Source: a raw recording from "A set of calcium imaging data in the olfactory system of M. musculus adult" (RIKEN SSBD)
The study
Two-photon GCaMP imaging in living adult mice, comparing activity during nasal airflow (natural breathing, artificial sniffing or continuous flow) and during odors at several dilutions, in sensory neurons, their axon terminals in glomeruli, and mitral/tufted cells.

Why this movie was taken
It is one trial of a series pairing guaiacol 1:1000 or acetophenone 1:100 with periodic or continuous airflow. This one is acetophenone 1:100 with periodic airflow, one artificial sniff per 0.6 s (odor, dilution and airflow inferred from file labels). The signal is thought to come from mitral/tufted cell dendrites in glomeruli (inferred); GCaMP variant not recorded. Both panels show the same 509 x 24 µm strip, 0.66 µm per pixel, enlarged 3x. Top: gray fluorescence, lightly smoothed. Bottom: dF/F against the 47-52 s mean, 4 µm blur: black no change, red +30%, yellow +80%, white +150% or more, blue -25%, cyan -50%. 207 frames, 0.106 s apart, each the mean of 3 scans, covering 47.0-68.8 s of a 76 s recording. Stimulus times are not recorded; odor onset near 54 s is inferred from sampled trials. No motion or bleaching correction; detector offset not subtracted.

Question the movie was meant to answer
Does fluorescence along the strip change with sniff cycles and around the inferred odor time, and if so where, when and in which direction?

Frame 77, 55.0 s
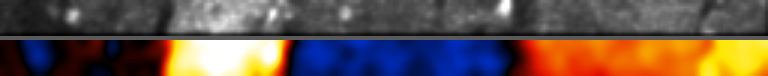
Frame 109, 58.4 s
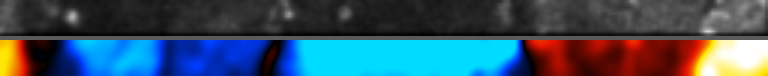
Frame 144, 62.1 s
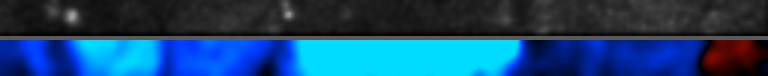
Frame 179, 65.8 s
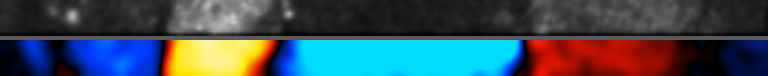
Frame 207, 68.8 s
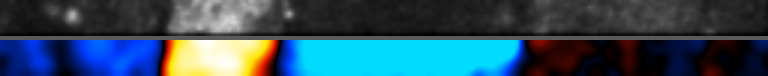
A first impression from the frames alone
A silenced glomerulus restarts seconds after the odor as sniff-locked bursts that grow, far larger than its airflow-only rhythm. Seen: the mitral/tufted tufts of the narrow glomerulus decay through their mean near 57 s. They keep sinking to about 62 s, with no obvious kink at the probable odor offset (~60.5 s). From about 63 s they fire once per sniff, with peaks growing from just below the mean to about 130%; their airflow-only modulation was about 5%. From the notes: the acetophenone trial under continuous airflow shows burst and silence but no late bursts. Inference: sensory neurons may leave adaptation or depolarization block as residual odor clears, so each puff again drives spikes. A circuit gain change or rebound is possible, but a rebound would be expected to fade. Nothing in the background predicts a response that is largest 8 s after the odor.

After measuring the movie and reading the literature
Silenced smell unit restarts, bursting with each sniff
In one recording, a small unit of a mouse's smell centre fell silent during a strong odor, restarted about two seconds after the odor apparently ended, and burst once per sniff for six seconds, growing far above its normal rhythm.

What cannot be tested comes first: there is no odor trace, no sensory-axon imaging, no replicate of this condition and nothing after 68.8 s. The cause is therefore inferred.

What is seen, in one trial: with one artificial sniff every 0.6 s, a narrow glomerulus responded strongly to acetophenone, fell below baseline by 57.3 s and sank to about half its starting fluorescence. The probable odor end is near 60.2 s. From about 62 s it fired once per sniff, with peaks climbing from -0.36 to +2.14, a rhythm about 12 times its airflow-only one and still rising slowly at the cut. Bursts occur in 1 of 6 regions and 1 of 5 movies: 0 of 3 guaiacol trials and 0 of 1 acetophenone trial with continuous flow, where the same territory shows only a slow hump. Averaging three scans per frame blurs peaks but cannot make six seconds of growth; the excerpt does hide the peak's end. Spill, motion and saturation were excluded.

Timing changed too. After acetophenone the right neighbour fired about 0.30 s and the left region about 0.39 s later in the 0.6 s cycle than with airflow alone; the left-edge region also appeared shifted, weakly. The right-edge region hardly moved and the central one stayed silent. The right neighbour did not shift in 2 of 2 guaiacol periodic trials. The last eight bursts came later by 10 ms per second, more than sampling alone gives in simulation.

My best explanation is recovery of overdriven input as acetophenone clears (about 50%). Three glomeruli fell silent in the same order in 2 of 2 acetophenone trials, and with periodic flow recovered in reverse order, the central one not within the movie. Sensitive glomeruli responding less at high concentration are published (PMC11908152). Several measurements speak against simple washout: the timing shift includes a glomerulus that was never silenced; that glomerulus dropped to about -0.5 after the continuous-flow odor; left and centre did not recover under continuous flow; and no decline was seen under periodic flow. A change of bulb inhibition is thus a serious rival (about 33%). A second odor delivery is less likely, because the best odor responders stayed quiet, but it is not excluded.

The nearest paper opened, PMC13066794, reports long-lasting odor-specific OFF activity in mouse glomeruli. What is left as new is narrow: growing sniff-locked bursts after silence, with shifted neighbours, in one trial. The likely source paper could not be opened, and its Figure 8 or S8 may show this.

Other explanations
1. Bulb circuit rebound or altered inhibition (about 33%; untested). For: timing shift in R and left; post-odor suppression of R, which had not been silenced; OFF responses in mouse glomeruli, proposed to reflect release of inhibition (PMC13066794). Against: C is silent from about 57 s, so its silence does not time the growth; no bursts in 3 of 3 guaiacol trials.
2. Recovery from adaptation with airflow alone as drive (about 8%). For: left and R regain rhythm; C regains its normal rhythm after a brief post-guaiacol silence in 2 of 2 periodic trials, without overshoot. Against: N overshoots its airflow rhythm about 12-fold.
3. Second odor delivery or valve leak from about 62 s (about 8%; delivery record absent). Against: E, L and R show no second odor response; N moves later, not earlier.
4. Artefact of recording or processing (under 1%). Each frame is the mean of 3 scans at 5.7 frames per sniff, which smears peaks and jitters timing. The simulation of this sampling does not give the latency drift, and it cannot give a six-second growth in one territory. Spill from N is absent across columns 96-160. Motion under 0.5 um, no repeated frames, no saturation in N. The 22 s excerpt hides what follows, so 'largest at 8 s' may only mean 'still growing at the cut'.

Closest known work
Nearest: PMC13066794 (passages opened). Same: mouse mitral/tufted glomeruli carry odor-specific activity for tens of seconds after odor; ON and OFF patterns anticorrelated; rebound and release of inhibition discussed. Left as new: one silenced glomerulus restarting as sniff-locked bursts that grow for 6 s, with a timing shift in neighbours under controlled airflow; not seen in the passages read.
- PMC11908152 (preprint, passages opened): sensitive mitral/tufted glomeruli often respond less at higher concentration, acetophenone among the odors. Differs: concentrations compared, not recovery after one odor.
- PMC6045664 (passages opened): sensory axons; discusses sodium channel inactivation limiting spikes at high odor. Differs: no post-odor restart in passages read.
- PMC4585128 (passages opened): 30 s odor gives peripheral habituation lasting minutes. Differs: reduced, not enlarged, responses.
- PMC4672005 (passages opened): used for the concentration-latency definition.
- PMC7378796 (passages opened): sniff-locking; cites Iwata 2017. No post-odor restart in passages read.
- PMC6175855 (passages opened): single-glomerulus optogenetic drive; no late restart in passages read.

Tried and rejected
- Motion, saturation, repeated frames, splice: rejected.
- Light spilling from N: C between 96 and 160 has essentially no late rhythm; left and R have their own phases.
- Wrong assumed sniff period: independent estimates 0.5994 (C, 2 guaiacol trials) and 0.601 (E); timing shift survives 0.597-0.601 s.
- Sampling alone as cause of latency drift: simulation rejects it; a slower rise is not rejected.
- Monotonic drift over all 12 bursts: not so; half-rise goes 158 to 119 ms while peaks are small, then to 165 ms. Only the last 8 are used.
- Disinhibition timed by C's silence: C is flat throughout growth.
- Mere return of airflow response: rejected by size.
- 'No response in continuous flow': refined to no bursts but a slow hump.
- 'All three fire late' from my first version: narrowed, because N's airflow rhythm is too weak to define a shift.
- Part of a check's output was cut off and recomputed in a check.

